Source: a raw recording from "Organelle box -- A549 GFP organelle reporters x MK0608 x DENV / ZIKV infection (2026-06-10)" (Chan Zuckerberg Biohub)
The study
Live A549 human lung adenocarcinoma cells, each well carrying one GFP organelle marker and one mCherry virus sensor, are imaged uninfected or infected with dengue or Zika virus, with the replication inhibitor MK-0608 or its solvent DMSO.

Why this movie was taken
It is one of 16 fields from well C4 (Zika virus, DMSO vehicle, no inhibitor); uninfected and MK-0608 wells were filmed for comparison. Top left: GFP-SEC61B, an endoplasmic reticulum marker. Top right: label-free phase, one plane. Bottom left: mCherry pAL17, a Zika translocation sensor; from general knowledge, not the record, such sensors are anchored in the ER and move to the nucleus when cut by the viral protease. Bottom right: merge, GFP green and mCherry magenta. Spinning-disk confocal, 0.352 µm per pixel. Only four frames, at 0, 6, 12 and 18 h after the first; filming began a few hours after virus was added (exact delay and dose not given). GFP is a maximum projection that may not span the full cell depth. Gamma is 0.7, contrast is fixed and bright parts can saturate; bleaching, drift and focus are uncorrected. Cells may move, divide or detach unseen between frames.

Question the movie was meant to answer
In Zika-infected cells without inhibitor, do the ER marker, the sensor's location and the cells' appearance change over 18 h, and if so, when and in which cells?

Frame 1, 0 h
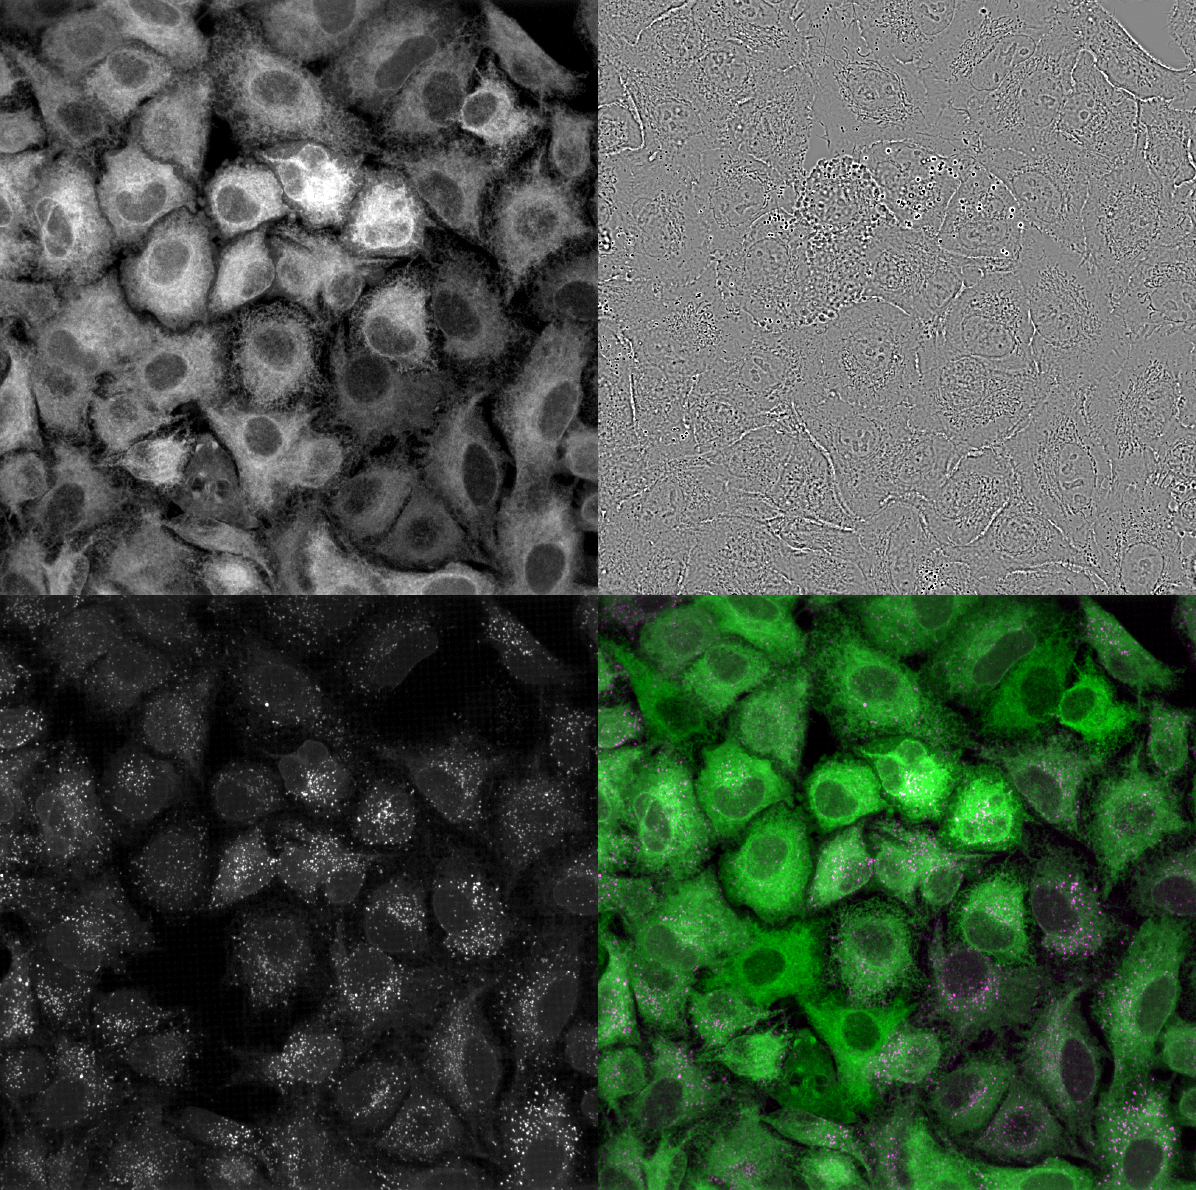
These A549 cells form a nearly confluent sheet, and early in Zika infection most still have an ordinary-looking ER. SEC61B, part of the channel that feeds new proteins into the ER, marks a network that is dense around the nucleus, continuous with the nuclear envelope and lacy toward the cell edge. Zika translates its polyprotein on this membrane and, in other work, folds it into replication compartments. The viral protease should also cut the ER-anchored sensor, freeing mCherry to enter the nucleus; a sensor of this design began to move about 8 h after dengue infection (PMC9640912). The movie tests whether protease activity and ER remodelling appear together, and in which cells.

For now, no nucleus stands out with strong sensor signal. Most of the sensor is a diffuse cytoplasmic haze, typically somewhat stronger than the signal over the nucleus, as in uninfected cells. Bright puncta, often beside the nucleus, hold only about a fifth of it. They do not look like the ER network and are just as common without virus, so they may be aggregates or mCherry persisting in lysosomes. Several SEC61B-positive cells have almost no sensor, so they could not report infection.

A few central cells already have compact, very bright ER, and phase shows clustered refractile granules nearby. Similar cells occur in uninfected fields, so uneven marker expression or cell state is enough to explain them. One dim cell lower down contains rounded, marker-poor spaces, which a single time point cannot interpret.

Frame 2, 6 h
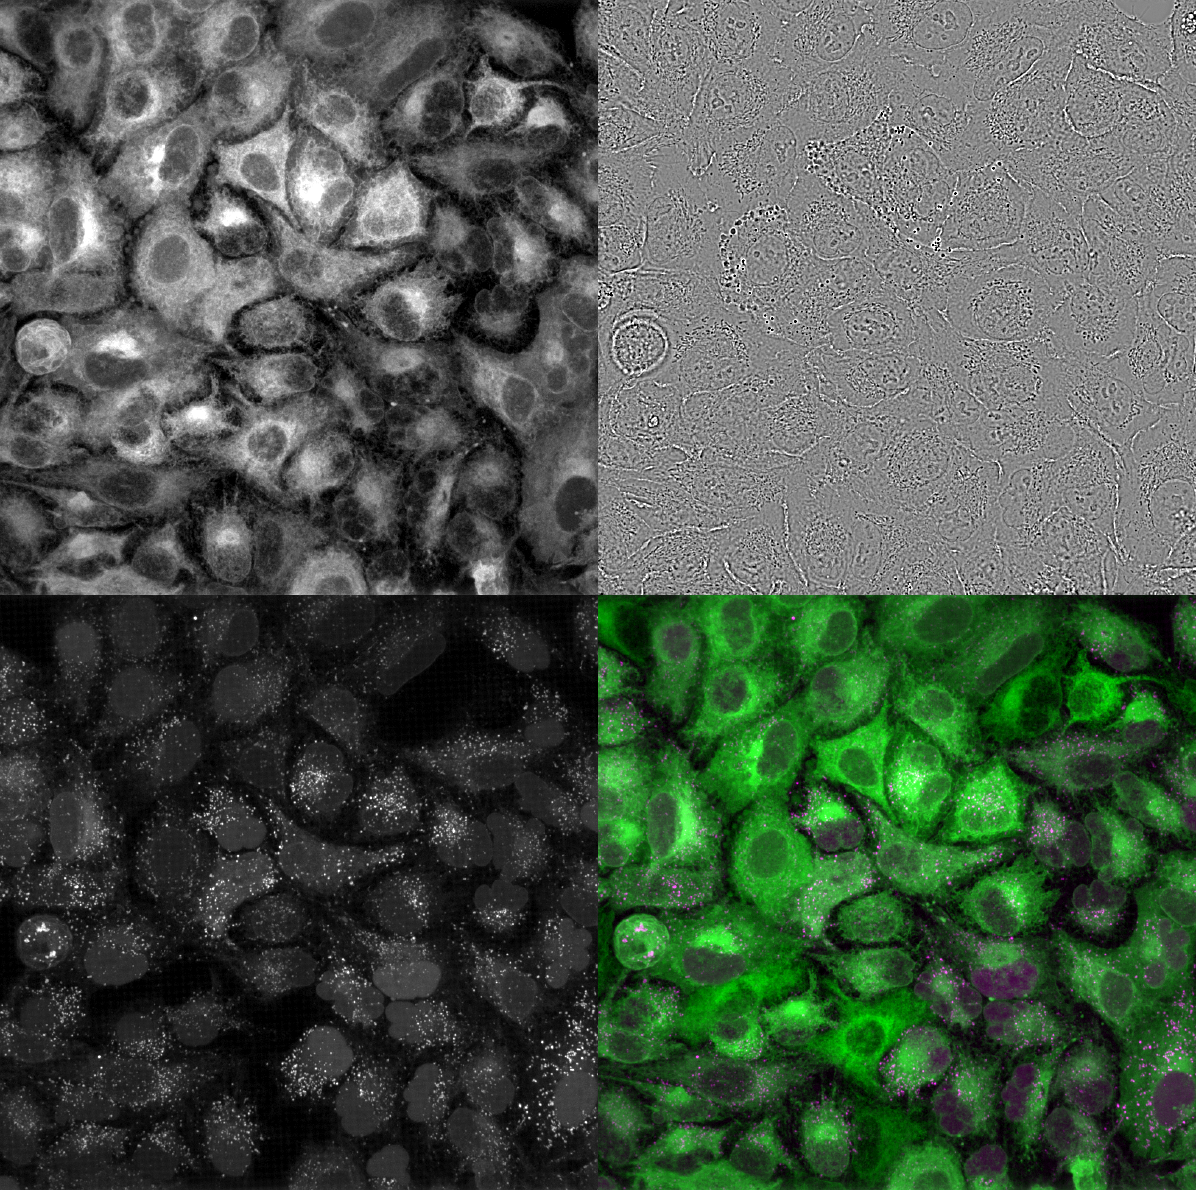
Zika has probably begun to act on much of the sheet, and ER gathering is so far the more widespread sign. In many cells SEC61B has collected into a dense patch on one side of the nucleus, leaving a thinner outer network; such patches have risen from about 20 to 44 in this field, against about 11 and 24 in two uninfected fields at this time. In other work Zika concentrates ER beside the nucleus together with its non-structural proteins and double-stranded RNA (PMC10754076). Several nuclei are indented or lobed beside the patch, although a few A549 nuclei are lobed without virus.

Sensor relocation is only starting. A minority of nuclei, about ten and mostly in the lower centre and right, are now clearly brighter than any at 0 h, as expected if viral protease has cut the sensor from the ER. Many cells with a bright ER patch still have nuclei within the uninfected range. Either ER gathering comes first or the cut sensor needs longer to build up above the haze. The puncta persist, so they are probably a separate pool, such as lysosomal mCherry.

The change is uneven: some cells keep an evenly spread ER, including a sensor-poor one that cannot report infection. The compact, bright ER seen centrally at 0 h still does not predict sensor release, since one such cell lacks a clear sensor-filled nucleus. One cell has rounded up, with clumped sensor; division or death could explain it.

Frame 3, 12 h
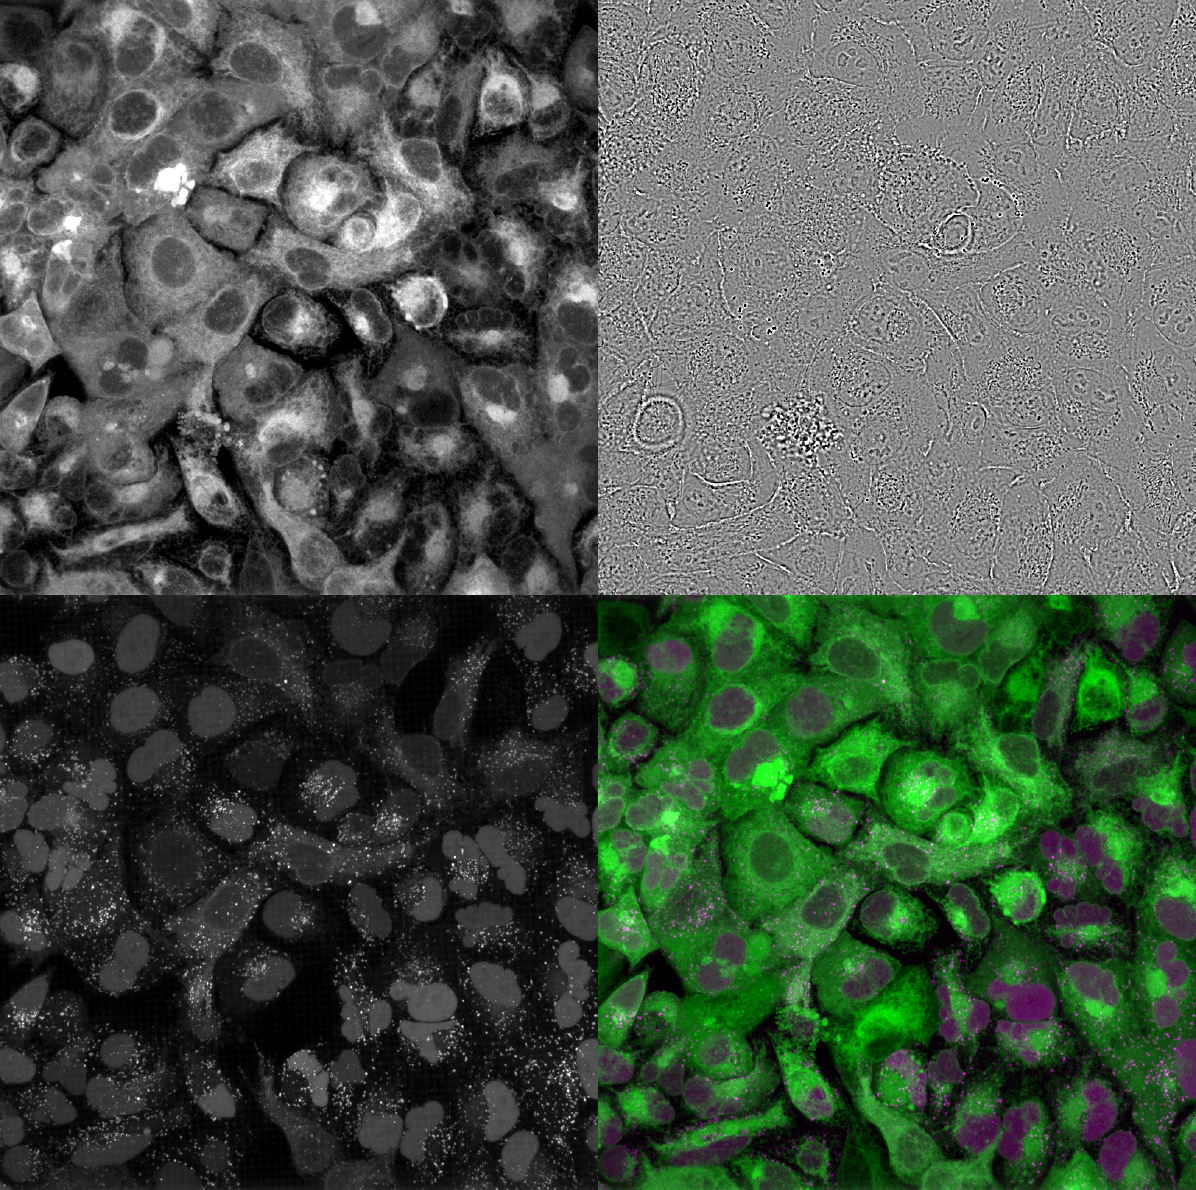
Viral protease activity has probably spread through most of the reporting cells, and this interval brings the main step in sensor release. Clearly sensor-filled nuclei have risen from about 5 to 33, while two uninfected fields at this time have almost none. Many were dim at 6 h, including most of a group in the upper left, so these cells crossed the detection threshold later than the lower-centre cells. Their cytoplasmic haze has faded as the nucleus filled, as expected if sensor moved rather than simply being made. The response is still not universal: the large central cell keeps an evenly spread ER and a nucleus no brighter than at 6 h, which suggests it is uninfected or lagging.

ER remodelling has advanced in form more than in number. SEC61B forms tighter juxtanuclear masses, and many nuclei are now deeply lobed around them, perhaps pushed by the mass or pulled by the cytoskeleton. Some cells with sensor-filled nuclei, including one of the brightest, also contain smooth, round SEC61B-rich bodies, possibly membrane whorls or virus-induced inclusions. In at least two of these cells the rest of the SEC61B has become an even haze with no visible network, so the peripheral ER may have been largely rearranged, or the marker redistributed.

Damage is now appearing: one cell below the large central cell has broken into blebs and refractile granules, consistent with apoptosis. Others have rounded up, one with a sensor-filled nucleus; rounding alone need not mean death. Whether Zika killed the blebbed cell is unclear, since its earlier state cannot be traced securely across six hours.

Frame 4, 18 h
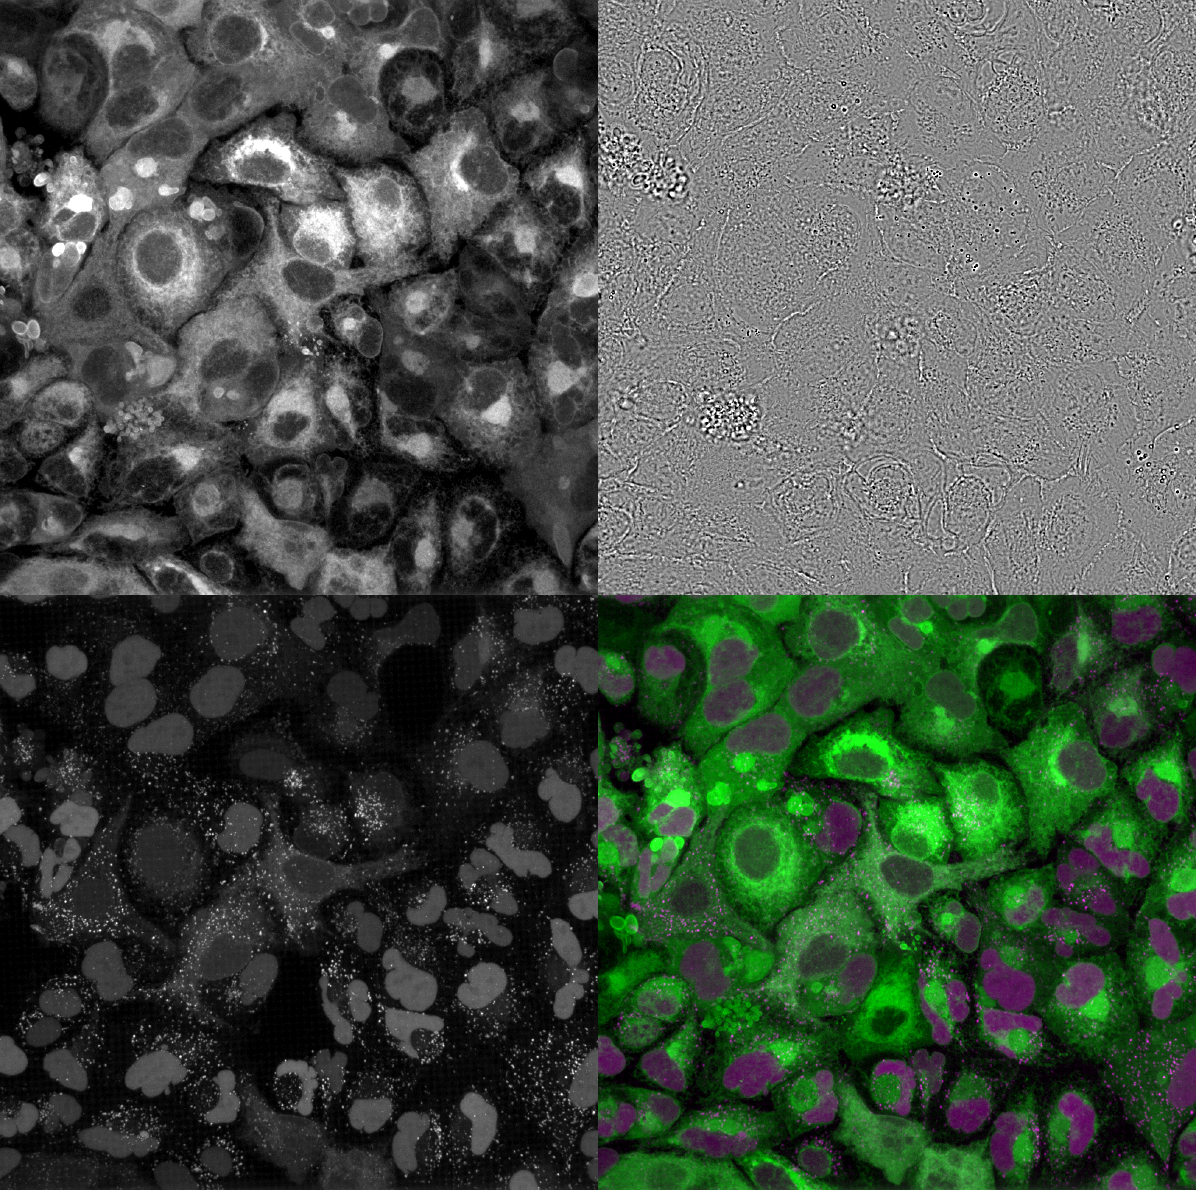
Zika infection now appears established in most reporting cells, and it is still advancing. Clearly sensor-filled nuclei rise from about 33 to 42, most of those matched to 12 h are brighter, and newcomers appear: two cells in the upper part of the sheet that had cytoplasmic haze and dark nuclei at 12 h now have nuclei about twice as bright, one with a new SEC61B crescent beside it. SEC61B masses are more compact, and in several lower cells the sensor-filled nucleus curves into a C around one. In other work on infected A549 cells, Zika replication vesicles and ER gather at the microtubule-organising centre inside a vimentin cage and need microtubules to do so (PMC13288479), whereas another study found the movement of ER clusters independent of microtubules (PMC10754076). The force on the nucleus is therefore open.

The large central cell has gathered its ER into a bright, symmetrical ring. Its round nucleus holds only weak sensor, though about 1.4 times the 12 h level, so it may be at an early stage. Its elongated neighbour has clear cytoplasmic sensor but a nucleus at only about 0.6 of that level, suggesting it is uninfected or lagging.

Cell breakdown has increased, with about five clusters of refractile granules, one matching a heap of SEC61B-lined blebs. At the left edge a blebbing cell contains one of the brightest sensor-filled nuclei, the first direct overlap of protease readout and breakdown. Late Zika cytotoxicity is plausible, but an uninfected field also contains a cluster, and wild-type A549 cells stayed confluent for six days after low-dose Zika (PMC7349056), so crowding, phototoxicity or marker overexpression could contribute.

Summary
Zika makes and replicates its proteins on the ER. Here SEC61B reports ER shape, and nuclear mCherry is taken to report viral protease cutting the ER-anchored sensor. At 0 h most A549 cells had a spread ER network and no clear nuclear sensor. By 6 h SEC61B had gathered beside nuclei in many cells (dense patches rose from about 20 to 44), but only a minority of nuclei, mainly in the lower centre and right, clearly held sensor. The main sensor step came between 6 and 12 h, when strictly scored sensor-filled nuclei rose from about 5 to 33, including most of an upper-left group. ER masses were tighter, many nuclei were lobed, and blebbed cell remains had appeared. By 18 h filled nuclei reached about 42, newcomers still appeared, some nuclei curved around SEC61B masses, and clusters of blebs and granules were more numerous. Probably infection was asynchronous, with ER gathering becoming widespread one interval before clear sensor release and cell breakdown becoming evident later. A few reporting cells, including the elongated central one, never showed nuclear excess. Sensor puncta persisted throughout and are as common without virus, so they are a poor infection readout.

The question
Largely answered for ER and sensor, partly for cell damage. ER gathering is widespread at 6 h; sensor relocation starts then, becomes widespread at 12 h and still rises at 18 h. A second field of this well shows the same order. The order may still reflect a detection limit, because released sensor must build up above the cytoplasmic haze, and six-hour gaps hide the true sequence. Two uninfected fields showed neither change, and one infected field with MK-0608 gained filled nuclei mainly at 18 h, so the sensor response follows infection and is delayed by blocking replication. Single fields cannot give well-level rates. Breakdown rises by 18 h, when one blebbing cell has a sensor-filled nucleus, but no dying cell is securely traced from an earlier sensor-positive state and an uninfected field also contains debris. Sensor-poor cells are uninformative, and compact bright ER also occurs without virus. Per-cell tracking of nuclear-to-cytoplasmic sensor in all wells at shorter intervals would settle the order.

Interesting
1. Nuclei become lobed or C-shaped around compact SEC61B masses (12–18 h). The association is clear; the force is unknown, and a few nuclei are lobed without virus. Published work disagrees on whether microtubules gather these ER masses (PMC13288479, PMC10754076). Stain NS3, double-stranded RNA, lamin, tubulin and vimentin, and perturb microtubules during faster imaging.

2. Smooth, very bright SEC61B bodies appear by 12 h, some in cells with sensor-filled nuclei, and a few such cells lose any visible ER network, leaving an even haze. The bodies could be membrane whorls, inclusions or marker-driven ER stacking; none were obvious in two uninfected fields. Their identity is uncertain. Use correlative electron microscopy, and compare endogenously tagged SEC61B.

3. The elongated central cell keeps cytoplasmic sensor with a nuclear level only about 0.6–0.8 of it through 18 h, although many nearby nuclei respond. It may have escaped infection, be protected by interferon, or have an unresponsive sensor. I am fairly sure of the difference, not of its cause. Stain viral antigen and interferon-induced proteins, and repeat with JAK inhibition.

